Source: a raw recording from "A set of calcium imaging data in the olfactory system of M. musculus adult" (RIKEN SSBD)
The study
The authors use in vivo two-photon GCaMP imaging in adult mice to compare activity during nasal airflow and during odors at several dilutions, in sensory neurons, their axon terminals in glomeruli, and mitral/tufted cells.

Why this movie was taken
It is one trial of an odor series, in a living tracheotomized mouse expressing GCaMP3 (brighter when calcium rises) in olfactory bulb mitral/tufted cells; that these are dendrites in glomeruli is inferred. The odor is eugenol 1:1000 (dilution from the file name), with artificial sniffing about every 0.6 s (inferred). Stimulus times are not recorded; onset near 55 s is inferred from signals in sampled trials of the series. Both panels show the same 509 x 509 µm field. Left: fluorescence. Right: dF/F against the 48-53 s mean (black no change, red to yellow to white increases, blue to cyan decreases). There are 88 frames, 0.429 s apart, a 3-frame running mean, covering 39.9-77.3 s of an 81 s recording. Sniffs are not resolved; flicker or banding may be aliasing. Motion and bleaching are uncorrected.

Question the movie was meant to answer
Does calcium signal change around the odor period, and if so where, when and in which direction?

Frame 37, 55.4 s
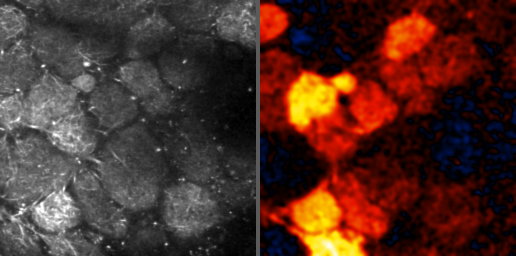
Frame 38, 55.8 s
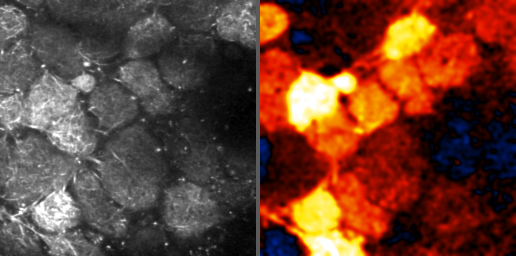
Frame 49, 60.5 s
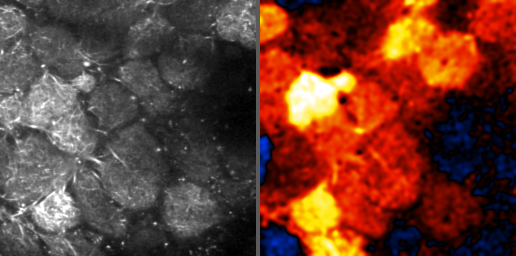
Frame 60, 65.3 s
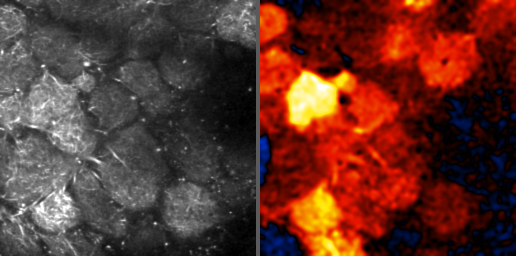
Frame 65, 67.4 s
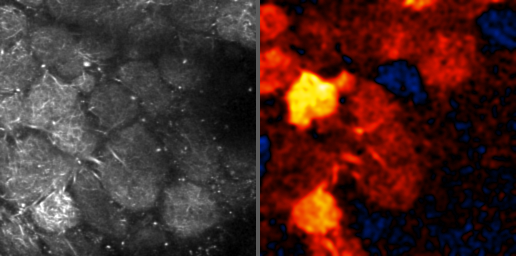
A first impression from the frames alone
An overlooked territory falls during odor and rises above reference after it. Seen: this patch is weakly below reference in much of the odor period (clear near 55.4-61 s, fragmenting by 65 s). From about 68.3 s it turns positive, forming a glomerulus-sized raised patch near 70-71 s that fades but is still faintly raised at 77.3 s. The same place was raised at 40.8-41.6 s, so it can carry its own signal. The notes set these decreases aside as too diffuse to call suppression. The later sign reversal in the same place makes suppression with rebound worth reconsidering, and it would match the field-edge strip. Inference: lost tonic or airflow-driven input, or lateral inhibition, released at odor offset. Both signs are small and the baseline is dim, so hemodynamics or drift remain serious rivals.

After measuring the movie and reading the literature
A quiet glomerulus dips during odor, brightens after
In a mouse's olfactory bulb, one dim glomerulus that eugenol does not excite loses some dendrite contrast during the odor and is about 10% brighter for a few seconds afterward, in both of the two recordings available, but tissue beside it brightens too.

First, what is missing. There is no blank airflow trial, calcium-insensitive channel or axial-position record, so a neural cause cannot be proven. Adjacent dim tissue also follows much the same brightness trace, which the first reader named as grounds for doubt.

Most glomeruli in this field brighten when eugenol arrives near 55 s. The first reader noticed one dim, filament-rich territory that seemed to do the reverse. I examined that one territory in the two trials available.

The rise after odor is real in 2 of 2 trials. Brightness steps up by 12% and 11% as neighbors decay near 67-68 s and fades to about 4%. No earlier value exceeds 7.4%. Pixels chosen in either trial show it in the other.

The fall is not established by brightness, which drops 1-4% and was already drifting in the main trial. Excited neighbors leak light into dim tissue, so I measured the contrast of the dendritic filaments. It falls 10% and 15% during odor, then rises 16% and 14%. During odor, 7 of 9 independent blocks in the main trial and 9 of 9 in the second lie below every pre-odor block. After odor only 2 of 4 in each exceed every pre-odor block, since contrast was also high near 41 s. The overshoot is therefore firmer in brightness than in contrast.

Lateral motion is too small to matter. Bright puncta nearby stay level during odor on average and do not rise afterward, although two of eight dimmed. A strip at the field edge shows the same sequence more strongly.

How private is it? Of 9 quiet tiles, 1, in the patch core, shows both contrast signs in both trials, narrowly for the main-trial fall. Three fall in both, and 5 gain brightness after odor. The tissue to the right shares the brightness change, but its contrast barely rises.

My reading is modest suppression of ongoing mitral/tufted activity (about 60%) and a neural rise after odor (about 75%). Whether the rise is caused by the suppression, is a separate OFF response, or partly a return to the level near 41 s is untested, as are reduced airflow or receptor drive and lateral inhibition.

Suppressed mitral/tufted glomeruli are known; the nearest opened paper links most such cases to reduced glutamate drive. The likely source paper and Economo 2016 could not be read. This is a small, repeatable case of a known kind.

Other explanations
1. Hemodynamic or regional optical change, about 20%. For: dim tissue to the right moves alike; no reference channel. Against: change within about 1 s of the inferred odor end; puncta do not rise; the round glomerulus below moves oppositely. After odor, right-tissue contrast hardly rises (1.055 and 0.986 against 1.186 and 1.161 in the patch), so filaments separate the two regions better than brightness does.

2. Axial drift, about 8%. Not measured directly. Against: reversal at odor end in 2 of 2 trials. Puncta contrast does decline slightly late, which could be a small focus change, but in the opposite direction to the filaments.

3. The dip is pre-odor drift, about 15% (dip only). For: raw main trace already down; trial 2 contrast sliding. Against: 7 of 9 and 9 of 9 odor blocks below the pre-odor minimum.

4. Neighbor light lowering apparent contrast, about 12% (dip only). For: 3 of 9 quiet tiles fall in both trials. Against: the patch half far from the excited glomerulus falls as well (0.92, 0.90). It cannot explain the rise.

5. The rise is recovery to the level near 41 s, an independent OFF response or a changed sniff, about 40%. For: contrast near 41 s reached 1.14 and 1.16. Against recovery alone: raw brightness exceeds every pre-odor value, 12% against 6.5-7.4%.

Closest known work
Nearest opened: PMC8059884 (passages), dual glutamate and calcium imaging of mitral/tufted glomeruli. Same: odor can push glomerular calcium below baseline, usually with reduced glutamate drive; rare under anesthesia (1.8% of glomerulus-odor pairs). Left as new here: a repeatable rise after odor in one weakly suppressed glomerulus, and filament contrast as a way to see suppression under neighbor glow. I did not find either in the passages read, which is not proof of absence.

PMC11908152 (passages): awake mice, more excitation gives more suppression in subsets of mitral/tufted glomeruli. No rebound in passages read.

PMC6597857 (passages): artificial inhalation; imaging detects few suppressed cells because detection depends on baseline activity.

PMC3610170 (passages): apparent offset responses from sniff bursts in awake mice; sniffing here is probably artificial.

PMC13116878 (passages): glomerulus-specific basal activity, partly airflow-driven.

PMC7335155 (passages): receptor-neuron antagonism in mixtures; inhibitory responses more easily seen in glomeruli than in cell bodies.

PMC6474342 (Economo 2016): not available. Probably the closest case; known only through citations.

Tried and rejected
- First script failed for a missing library.
- Decoded color panel gave only approximate values; same sign as the grey panel, not used for main numbers.
- Pre-odor (40-47 s) maps do not match across trials (r=0.07), odor (0.92) and post-odor (0.74) maps do; the area used includes the round glomerulus, which inflates the last two.
- Raw brightness as proof of the fall: rejected, not separable from drift in main.
- Lateral motion as the cause: rejected.
- A first puncta set included spots bordering the excited round glomerulus (up to 1.3 during odor), so its mean (1.07 main) is unreliable; the set away from it replaced it.
- Claim that quiet glomeruli in general are suppressed: dropped after the tile count.

PROCESSING. The 3-frame running mean blurs onset by about 0.4 s and makes adjacent frames dependent, so non-overlapping blocks were used; it cannot create opposite signs. The choice of 48-53 s as reference can create small raw dips, and the excerpt starts at 39.9 s, so the earlier baseline is unknown. Fixed contrast and unknown offset may scale amplitudes. Removing gamma correction changes contrast values by 0.03 or less in the patch. Compression of 8-bit frames adds noise but would not be expected to repeat across trials.

